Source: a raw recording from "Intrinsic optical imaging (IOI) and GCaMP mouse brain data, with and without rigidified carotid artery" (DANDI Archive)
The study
The right common carotid artery of adult mice was stiffened with calcium chloride, or given saline as a sham. Neurons expressed GCaMP6s from an intravenous virus. Weeks later, calcium fluorescence and haemoglobin absorption were imaged together through the intact skull in awake mice at rest, to ask how neurovascular coupling varies between cortical areas and whether a stiff carotid alters it or resting-state connectivity.

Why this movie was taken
It is one recording of many, not chosen for its content. Male sham mouse M32, about 3 weeks after surgery, is head-fixed on a treadmill. Both hemispheres of dorsal cortex, front at top; left and right may be mirrored. Left: GCaMP6s fluorescence. Middle: its change (brighter = more calcium; extra blood also dims it), -9.1% to +39.6%. Right: change in reflected 535 nm light (darker = more haemoglobin), -6.7% to +10.7%. Changes are relative to each pixel's median in the clip, without motion or haemodynamic correction. 180 frames, 0 to 59.67 s, about 0.33 s apart, each averaging 5 raw frames. Columns are interpolated, so fine vessels look broken. No stimulus; treadmill movement is flagged 19.9 to 34.3 s (may include about 1 s either side). Scale not recorded.

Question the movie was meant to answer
How do calcium and blood signals vary over time and across the cortex, at rest and around treadmill movement, and how do they relate?

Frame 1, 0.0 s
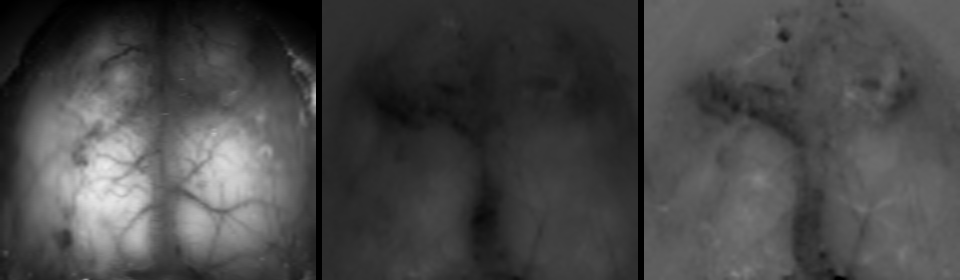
Here neurons and blood vessels work as one supply system across the dorsal cortex of both hemispheres. In neurons, spiking lets calcium in, and GCaMP6s reports it as brighter fluorescence. Known neurovascular coupling then has active neurons, interneurons and astrocytes relax arterioles, so blood volume typically rises about a second later, and pial veins drain toward the midline sagittal sinus. Haemoglobin absorbs 535 nm light, so extra blood darkens reflectance and also dims GCaMP6s. Locomotion adds arousal, broad neuromodulator release and systemic circulatory changes, so the bout later in this clip will test how activity and blood move together. This sham mouse has an unstiffened carotid.

The cortex is now quiet: GCaMP6s sits near its clip median, only slightly higher over posterior cortex on both sides, with no focal activation. The raw fluorescence, crossed by absorbing branching vessels, reflects expression and optics as well as activity. Reflectance is also near median over most parenchyma, but is lower along the midline and a band arching toward one frontal side. The same path is dim in the calcium panel, so it probably holds extra blood, perhaps in the sinus and a tributary, rather than silenced neurons; slight brain or skull motion could contribute.

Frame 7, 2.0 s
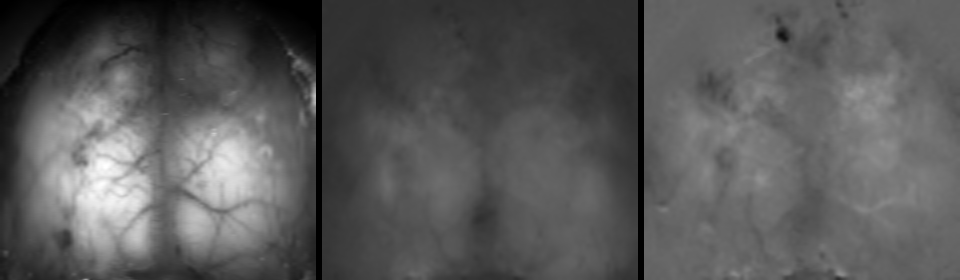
Neurons in both hemispheres have just become more active together, with no treadmill movement flagged. The initial posterior calcium elevation faded on one side but lingered posterolaterally on the other, while one frontolateral margin stayed dim. That side recovered by 1.7 s, then GCaMP6s rose by about 4 to 6% over middle and posterior cortex on both sides within about one frame. This looks like the start of a spontaneous resting event, probably shared input through callosal and thalamic pathways plus fluctuating arousal. GCaMP6s smooths spiking, so the underlying burst may be sharper.

Reflectance shows no matching jump. It has brightened slowly since 0.7 s, most on one side, as haemoglobin falls, so blood loss alone is unlikely to explain the sudden calcium rise. Any coupled dilation would still be due.

The midline reflectance darkening eases gradually, from about 3% to under 1% by 2.0 s, and the frontal darkening clears over a similar time, while posterior midline calcium dimming weakens only at 2.0 s. The vessel pattern in raw fluorescence does not move, so slowly falling venous volume is more plausible here than a brain shift.

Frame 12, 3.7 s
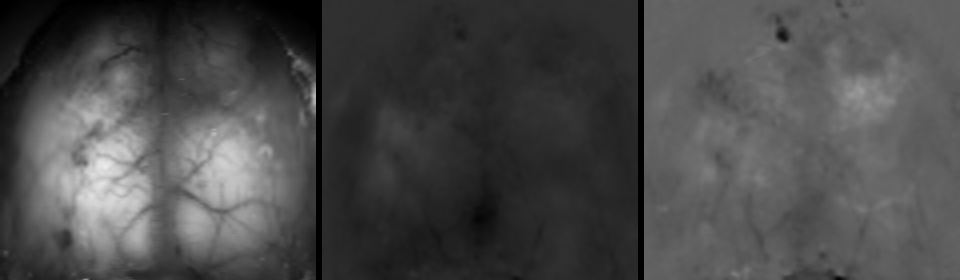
The synchronous burst ends and a blood response follows it. GCaMP6s stayed high over both hemispheres through 2.3 s, fell over the next second, and slipped to or slightly below its median by 3.7 s. Such a shared rise and fall suggests that a brief common drive switched off, probably followed by a quieter network state, with indicator decay slowing the visible decline. One lateral cortical patch stays relatively bright on one side, so the neurons there probably remain active longer or receive extra local input.

Posterior reflectance on both sides falls by about 1.4% between 2.0 and 3.0 s, with branching vessels standing out, then begins to recover by 3.7 s. A dip that is broad, bilateral and about a second behind the calcium peak fits neurovascular coupling at rest, and the added haemoglobin slightly deepens the calcium decline. Frontal cortex on one side barely takes part and stays bright, so local calcium does not simply predict blood volume everywhere.

The posterior midline calcium dimming returned as the burst faded; its weakening at 2.0 s was therefore probably overlap with the calcium rise, and persistent sinus blood is again plausible.

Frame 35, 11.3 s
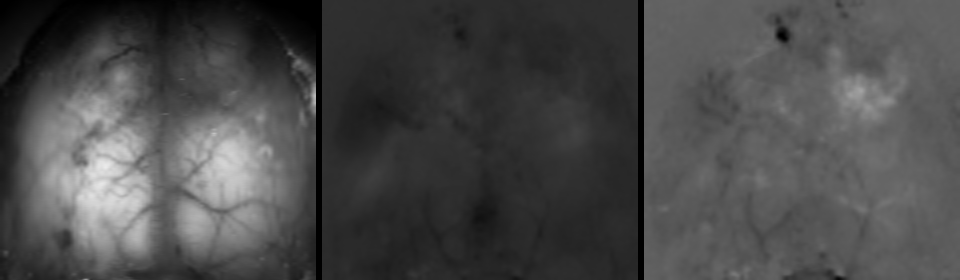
Resting cortex alternates between regional events and brief shared ones. After a quiet moment near 5 s, neurons along a lateral strip of posterior cortex on one side become active by 6.0 s and peak at 6.3 s; the matching area opposite joins, about half as strongly, by 6.7 s and outlasts it. The response is mirrored but unequal, perhaps through callosal or shared thalamic input to lateral sensory cortex.

Meanwhile frontolateral cortex dims on both sides, deepest near 7 s, then recovers by 10 s. Reflectance there hardly changes, so neurons probably fall quieter. A faint version returns on one side at 11.3 s.

Middle and posterior neurons on both sides then rise together, briefly at 7.7 s and again at 10.3 to 10.7 s. After the second event, posterior reflectance falls by about 1% by 11.3 s, as posterior vessels and midline darken in both signals. That lag of under a second again fits neurovascular coupling and venous filling. The vessel pattern does not move, so brain movement is not needed to explain it. Haemoglobin falls slowly over posterior cortex in the quieter seconds before, and the one-sided frontal patch stays bright, as if holding less blood.

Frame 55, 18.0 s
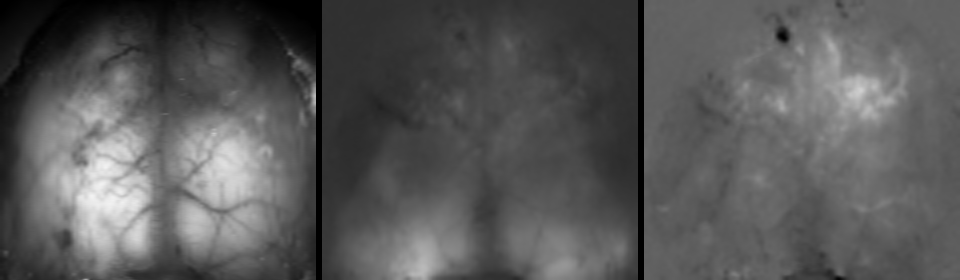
Posterior neurons on both sides are now strongly active, about two seconds before treadmill movement is flagged. One posterior side flickers on from 16.3 s, then GCaMP6s rises sharply on both sides by 18.0 s, probably in visual and neighbouring areas. Rising arousal, preparation to move or movement that the treadmill misses could drive it.

Brief regional events come first. Neurons in a mid-cortical patch on one side peak near 13.7 s, with activity about half as strong opposite, spread more broadly at 14.0 s, and are quiet by 14.7 s, when posterior reflectance has dipped by under 1%, a small coupled blood response. Frontolateral dimming returns by 15.7 s, then paired lateral patches appear from 16.7 s. Resting networks thus seem to trade activity, largely in mirrored areas.

Frontal cortex brightens in reflectance from 16.0 s, extending toward the midline by 18.0 s. Fine texture there brightens in both signals, so blood loss probably unmasks GCaMP6s, perhaps as surface or dural vessels constrict with arousal; the vessel pattern in raw fluorescence stays in place, which argues against a sideways brain shift. Posterior reflectance shows no matching brightening, so blood loss alone does not explain that calcium rise. No blood response to the 18.0 s burst is evident yet.

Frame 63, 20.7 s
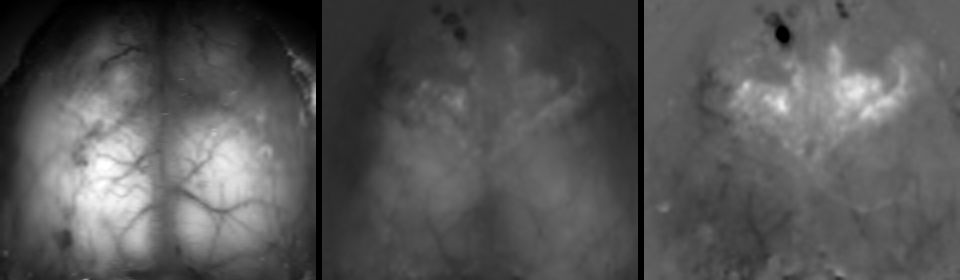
The posterior burst is now followed by a likely blood response, and a different set of neurons becomes active as treadmill movement begins. Posterior GCaMP6s stays high to 18.3 s and falls steeply by 19.0 s, leaving a lateral patch on one side that fades by 20.3 s. By 19.0 s posterior reflectance darkens along branching vessels and the midline, and the same vessels dim in the calcium panel. This lag of one to two seconds fits neurovascular coupling, with venous filling; the added haemoglobin probably exaggerates the calcium decline.

Between 20.3 and 20.7 s, just after the movement flag starts, GCaMP6s rises across medial mid-cortex on both sides, probably sensorimotor and parietal areas, while lateral margins stay dim. Locomotor drive and arousal are likely causes.

Frontal reflectance brightens further on both sides. The vessel pattern has still not shifted appreciably, so reduced blood in frontal surface vessels remains the better reading, although a change in depth or pressure between brain and skull could also lighten this region.

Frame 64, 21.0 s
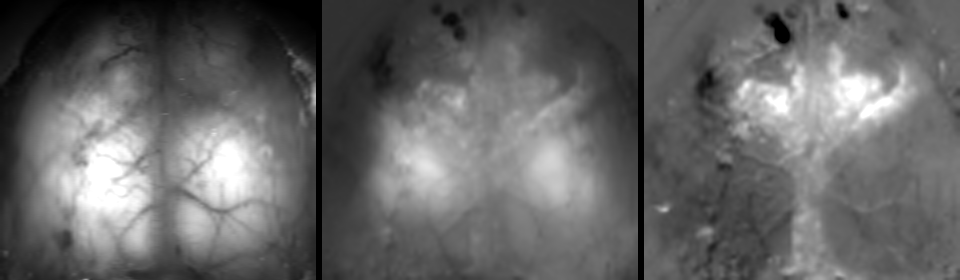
Neurons in mirrored mid-to-posterior patches on both sides become strongly active within a third of a second, early in the flagged movement. GCaMP6s peaks well off the midline, above a weaker rise across much of cortex, so the medial increase I described at 20.7 s now looks like the edge of a broader response. The patches probably cover limb or trunk somatosensory and parietal cortex, driven by stepping feedback, motor signals and arousal.

Reflectance does not brighten in matching patches, and on one side the surrounding posterior cortex even darkens, so local blood loss cannot explain this calcium rise. It is also too early for much vascular response to this new burst.

The posterior midline flips from dark to bright in reflectance across its full width, joined to the strengthening frontal brightening, while its calcium dimming gives way to brightening. In other awake mice, large veins draining to the sagittal sinus lose haemoglobin early in locomotion, before cortical blood volume rises (PMC11931294), so rapid venous emptying is plausible here. The vessel pattern on one posterior side also shifts slightly in this frame, and mottled texture appears there, so brain movement probably contributes.

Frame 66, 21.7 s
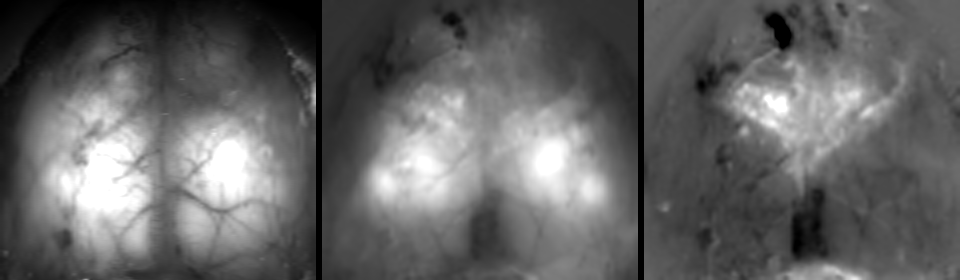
Neurons across both hemispheres recruit further as movement continues: the mirrored patches strengthen at 21.3 s, and by 21.7 s a second, more lateral pair of foci stands out. These may be whisker somatosensory or lateral visual cortex, since whisking and visual gain often rise with locomotion in mice, but area identity is a guess. On one side, activity also stays high further forward while reflectance there falls from its 21.3 s peak, so blood loss cannot explain that calcium signal.

The posterior midline turns sharply dark between 21.3 and 21.7 s in both signals. In the same frame the vessel pattern reverses its shift, so the brain has moved beneath the skull, and this displacement probably explains much of the change. The sinus may also refill after its brief emptying, perhaps through movement-related intracranial or venous pressure; the two cannot be separated here. Either way it is too abrupt and confined to be local neurovascular coupling.

Reflectance starts to fall over both posterior hemispheres, by about 1 to 2%, so dilation following this burst may just be beginning, with displacement adding to the darkening on one side.

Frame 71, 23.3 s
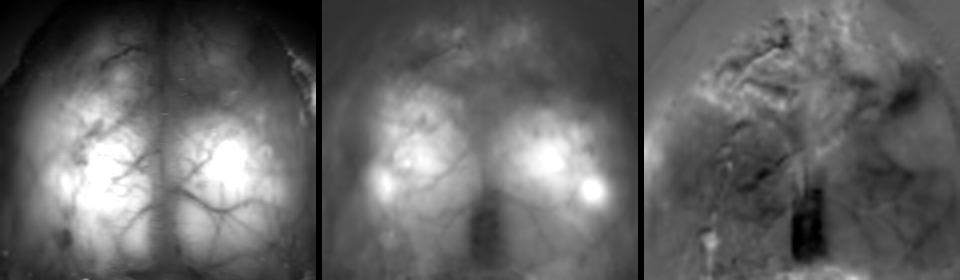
The vascular response to the movement burst has arrived while its neurons are still firing. Reflectance falls over mid-to-posterior cortex on both sides from 21.7 s, along branching vessels and diffusely beneath the active patches, and reaches about 2 to 4% below its value at 21.0 s by 22.3 s. It remains dark on one side and partly recovers on the other by 23.3 s. A lag of one to one and a half seconds behind the calcium surge fits arteriolar dilation and venous filling from neurovascular coupling, with a systemic circulatory contribution possible. Because added haemoglobin dims GCaMP6s, the calcium signal probably understates the activity there.

Neurons in the mirrored patches stay active, so this is sustained drive rather than a brief burst. The lateral foci sharpen, most strongly on one side, while activity between the patches and toward the front subsides, perhaps as ongoing sensory feedback outlasts the initial broad arousal.

Frontal reflectance brightening collapses over about a second, between 21.3 and 22.3 s, leaving paired light and dark edges along vessels. The vessel pattern is now displaced, so brain movement explains part of this collapse. The posterior midline stays dark, consistent with a filled sinus, a displaced one, or both.

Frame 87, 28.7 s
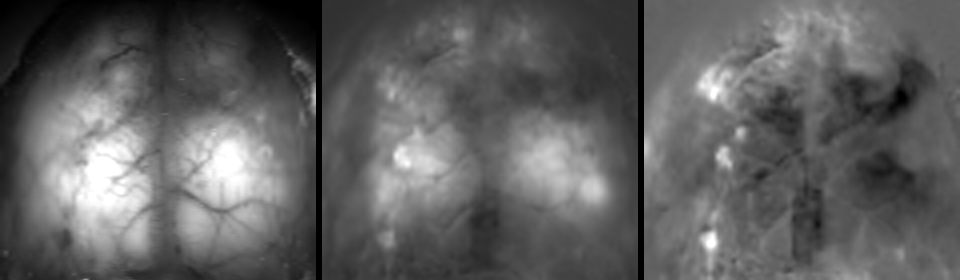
Sustained movement-related activity is waning while the blood response becomes more local. Neurons in the mirrored patches stay active through the flagged movement, but GCaMP6s declines unevenly, earlier on one side, and is clearly weaker by 28.7 s. Adaptation, falling arousal or changing gait could explain this. A small one-sided rebound near 26 s coincides with the brain briefly returning toward its resting position and reflectance rising, so it need not be neuronal.

On that side, a compact reflectance darkening persists beneath the active patch, fitting functional hyperaemia matched to continuing activity. Opposite, the broader darkening fades and bright spots strengthen by 27.7 s. One overlaps the remaining calcium core and another a fixed dark spot in raw fluorescence, so brain shift or local blood loss probably exaggerates that core.

The sagittal sinus is very dark for most of this time but lightens for single frames near 25.7 and 28.3 s, when the displacement eases, so its flicker is probably largely mechanical rather than a steady fall in venous volume. Medial frontal cortex darkens from 25 s, mainly on one side, without a matching calcium rise, perhaps through systemic or arousal-linked blood changes. Its weakening at 26 s, alongside the frontal texture, leaves brain shift a likely contributor.

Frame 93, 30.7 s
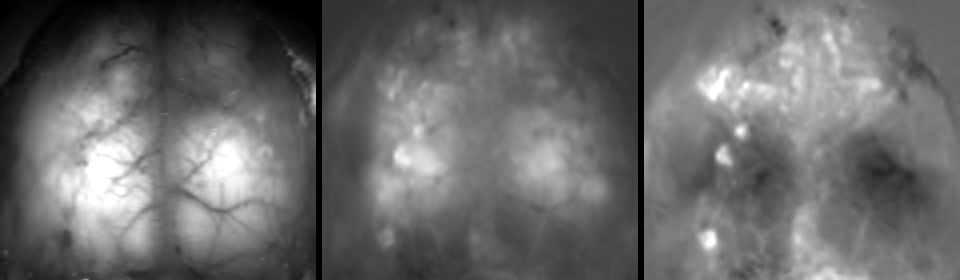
The movement-evoked activity keeps fading while the blood response beneath it persists on both sides. GCaMP6s in the mirrored patches holds until about 29.7 s, then weakens by 30.7 s, with movement still flagged. Reflectance is dark under both patches, fitting functional hyperaemia that outlasts its neural drive; since added haemoglobin also dims GCaMP6s, the neural decline may be somewhat exaggerated.

Medial frontal reflectance flips from dark to bright and back within single frames, is darkest at 29.7 s, and ends broadly bright. Arteriolar tone cannot reverse that fast, so brain shift or pressure changes with stepping are more likely, correcting my systemic-blood reading at 28.7 s.

The sagittal sinus darkening weakens at 30.3 s and clears by 30.7 s in both signals, as sharp vessel edges vanish. The brain has probably moved back, perhaps with venous emptying. The opposite patch's blood response reappears then, so its earlier fading was probably partly masking. The bright spots stay put, so shift alone explains them poorly.

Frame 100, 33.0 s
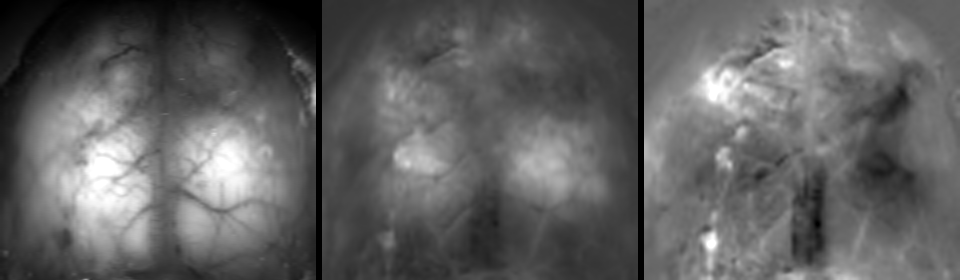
Neurons in the mirrored patches are still firing, but the drive is now uneven. GCaMP6s weakens on both sides until about 32.3 s. By 33.0 s one side gains only a little around its core, which stays level, while the opposite side gains more in a compact core. The small gain could reflect fresh stepping or a rise in arousal, and it has no matching reflectance brightening. The larger opposite gain comes as reflectance there brightens and the vessel pattern shifts, so blood and displacement probably account for much of it.

The blood response under the first patch holds steady, fitting sustained functional hyperaemia. Opposite, reflectance becomes mottled after 32.3 s, so its haemoglobin is harder to judge.

Between 32.3 and 33.0 s the sagittal sinus darkens again in both signals as sharp vessel edges return and a frontolateral band darkens on one side. Their shared timing suggests renewed brain displacement, perhaps with pressure-driven sinus filling. The calcium dimming near that band is therefore probably partly mechanical or haemodynamic rather than neuronal silence.

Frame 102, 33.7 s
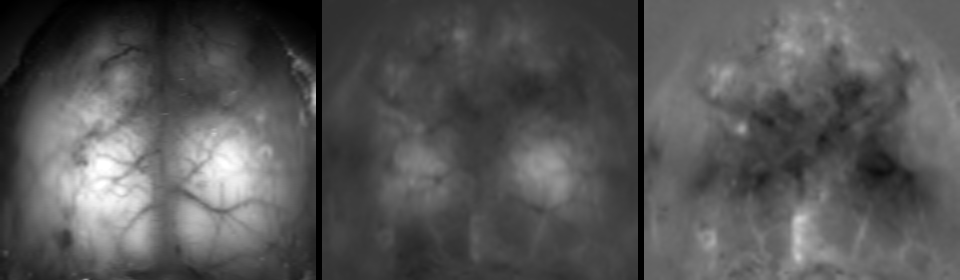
The movement-driven activity is shutting down as the flagged bout nears its end, and the brain is probably settling back. GCaMP6s falls in both mirrored patches by 33.7 s: one shrinks to a central core, while the other becomes weak and diffuse. Since the flag may run about a second long, stepping may already have stopped, withdrawing sensory feedback and arousal.

Blood outlasts this activity. The dark reflectance under the stronger patch persists and spreads slightly, as expected if dilation lags neurons, and the opposite response is readable again as the mottling clears.

Medial fronto-parietal reflectance darkens on both sides within one frame and stays dark, with some calcium dimming. That onset is too fast for dilation alone, so brain return probably unmasked existing blood volume. The sagittal sinus darkening breaks up, then one edge turns bright, fitting displacement, perhaps with venous emptying.

The bright spot over the weaker patch's core fades with the sharp frontal texture, so displacement explains that spot better than I allowed at 30.7 s and probably inflated the core at 33.0 s.

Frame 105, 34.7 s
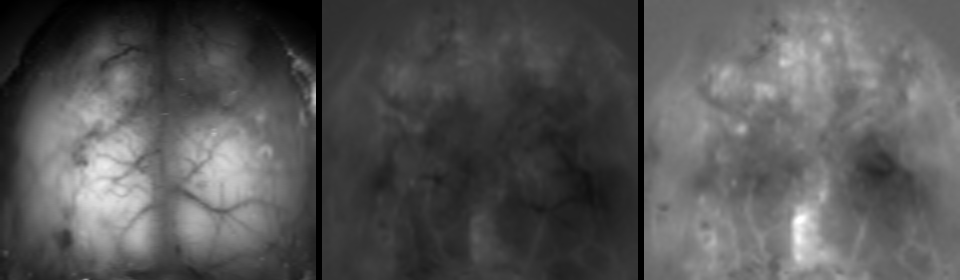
The movement-driven neuronal activity now switches off completely. In the weaker mirrored patch GCaMP6s has largely faded by 34.0 s, while the stronger one shrinks to a core and merges with a below-median surround by 34.7 s. This decline over about a second, as the movement flag ends, fits spiking that stopped abruptly, probably with stepping feedback and arousal, then slow calcium clearance and indicator decay.

Haemoglobin stays high beneath the stronger patch after its calcium signal is gone, directly showing hyperaemia outlasting activity. The opposite response is weakening. The deepest calcium dimming lies along the stronger patch's lateral edge, partly overlapping the dark reflectance, so blood probably deepens any neuronal quieting there.

Medial fronto-parietal darkening mostly lifts within one frame by 34.0 s, as the sinus brightens across its width and most of cortex lightens slightly. The vessel pattern is already back near its resting position and does not move during this change, so a short-lived blood-volume or pressure change, with venous emptying, fits better than sideways displacement; movement in depth cannot be excluded. The sinus keeps brightening to 34.7 s, as if venous volume is now low.

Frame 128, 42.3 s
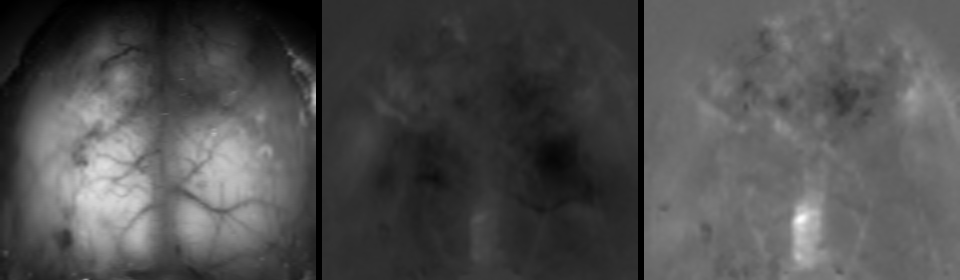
The cortex is recovering from the bout on two timescales: hyperaemia subsides first, while GCaMP6s in the formerly active mirrored patches falls below median and stays low. Beneath the stronger patch, the dark reflectance softens by 36.0 s and is nearly gone by 38.7 s, so dilation probably relaxes within a few seconds of the lost drive. Calcium dimming deepens there by 36.0 s, eases at 39.7 s, then returns as a compact core. Because it outlasts the blood signal and fluctuates, blood explains less of it than I suggested at 34.7 s; post-activation quieting or lower arousal is likelier, though the uncorrected optical signals leave some doubt.

Neurons along the lateral margins become briefly more active at 37.3 s, mainly on one side, so resting regional activity has resumed.

Medial frontal reflectance fades, then darkens between 38.7 and 39.7 s and stays patchily dark, from added blood or a small shift. The sinus's bright edge persists in both signals, suggesting a lasting brain offset or sustained lower venous volume.

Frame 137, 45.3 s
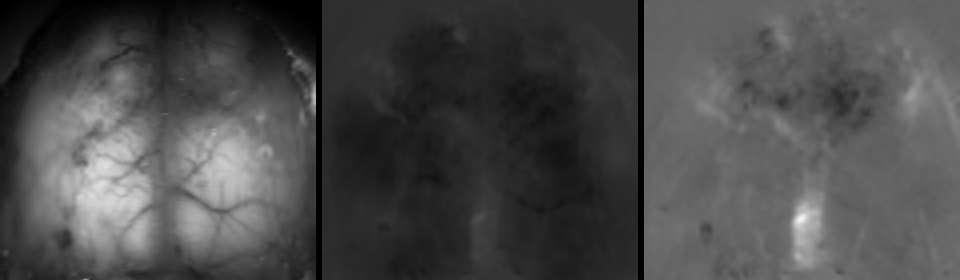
Resting cortex is again showing brief, roughly mirrored regional activity, while the post-movement quieting becomes less focal. GCaMP6s rises slightly in frontolateral cortex on both sides at 42.7 s, then falls by 43.3 s. At 44.3 s neurons in a more posterior lateral strip become active, mainly on one side, and are quiet by 44.7 s, when the cortex just ahead is dimmest. Reflectance over these lateral areas barely changes, so blood is unlikely to drive such quick swings; fluctuating shared callosal or thalamic input is more likely. The events may be too small or short to evoke a visible blood response.

The compact low-calcium core in the formerly stronger patch softens from 43.3 s and blends into a broadly below-median surround by 45.3 s. Its recovery without matching reflectance change supports local post-activation quieting that is wearing off, within a generally low-activity state.

Medial frontal reflectance stays patchily dark, slightly deeper by 45.3 s, while the sinus remains bright but is slowly fading. The vessel pattern is nearly back where it was before the bout, so gradual venous refilling, with a slow frontal blood-volume rise, fits better than a lasting brain offset, though a small one may remain.

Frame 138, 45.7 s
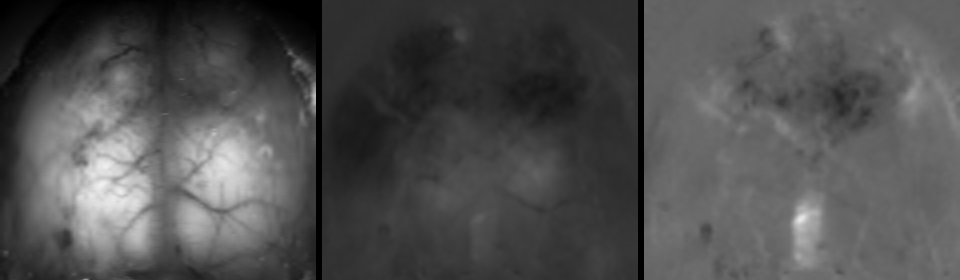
Neurons in mid-to-posterior cortex on both sides have just become active together, ending the quiet state that followed the bout. GCaMP6s climbs from below to modestly above its median within a third of a second, with a focus either side of the midline, stronger on one side, while frontolateral cortex stays dim. With no treadmill movement flagged, this is probably a spontaneous resting event like the one at 2.0 s, driven by callosal or thalamic input or a small rise in arousal. The rapid recruitment shows that these posterior networks remain excitable, so the earlier quieting was not a lasting loss of responsiveness.

Reflectance hardly changes beneath the foci, and the sinus's bright edge and frontal dark patches stay put, so neither blood loss nor a new brain shift readily explains the rise. A coupled blood response, if this event is large enough to evoke one, should follow in a second or two.

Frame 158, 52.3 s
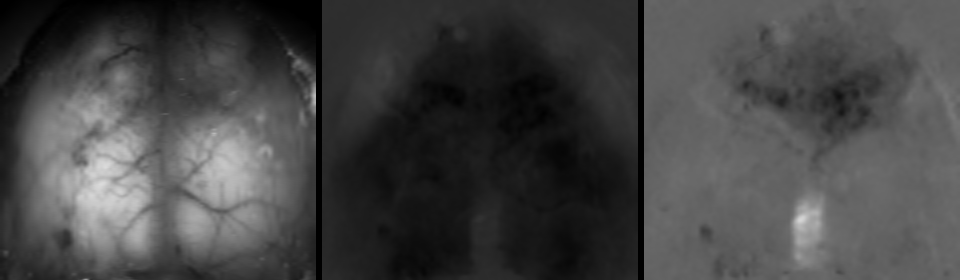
The spontaneous event has ended, and a brief blood response follows it. GCaMP6s peaks at 46.0 s and is back below its median by 46.7 s. Reflectance falls by about 0.6 to 0.8% beneath both foci from 46.0 to 46.7 s, with the sinus also darkening, then recovers by 47.3 s and overshoots slightly. The matching place and sub-second lag fit neurovascular coupling to a small resting event, probably with a post-response undershoot in blood volume.

Neurons across medial and posterior cortex then stay quieter together. The same focus on one side returns faintly at 50.0 s, with a weaker partner opposite and another small blood dip, and a small posterior patch on one side is active near 51 s. By 52.3 s calcium is low over most of both hemispheres, while frontolateral margins are relatively brighter. Posterior reflectance is not darkened by then, so this is probably a shared withdrawal of input or falling arousal, not blood masking.

Medial frontal haemoglobin signal deepens on both sides, partly in steps at 46.0 and 50.0 s, and its darkest spots coincide with the deepest calcium dimming, so absorption probably exaggerates frontal quieting. A slow blood-volume rise is plausible. The sinus's bright signal persists, slightly weaker.

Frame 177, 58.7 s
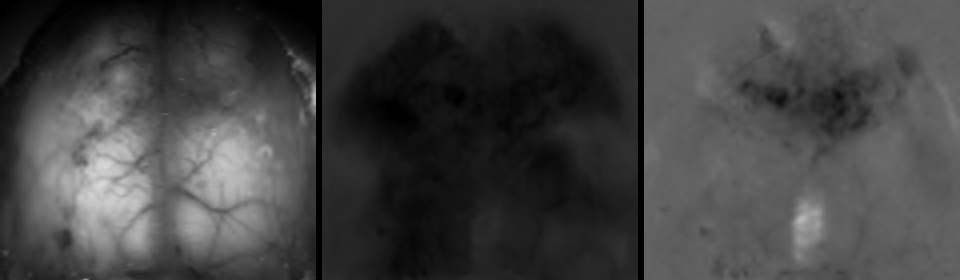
Resting cortex now reverses its regional balance: frontolateral neurons, relatively active at 52.3 s, fall quiet on both sides while posterolateral cortex recovers. Posterior GCaMP6s partly recovers by 53.3 s, and a small mid-cortical focus on one side is active from about 55 to 56 s, followed by a posterior haemoglobin rise of under 1% near 57 s. Low calcium reaches the frontolateral margins at 55.3 s, eases on one side at 56.7 s, then deepens on both sides at 57.7 s as paired posterolateral patches become relatively brighter. This contrast persists at 58.7 s, less symmetrically, with the deepest dimming shifting inward on one side.

Frontolateral dimming also preceded paired lateral patches at 15.7 to 17.0 s, so these networks probably alternate through shared callosal or thalamic input. Reflectance shows no darkening of matching shape or depth, which favours real neuronal quieting there.

Medial frontal dark spots stay fixed in both signals, so absorption or a lasting offset still exaggerates local calcium loss. Their surrounding reflectance darkening no longer deepens clearly and thins toward the front by 58.7 s, so any slow blood-volume rise has probably levelled off. The sinus's bright signal weakens a little further.

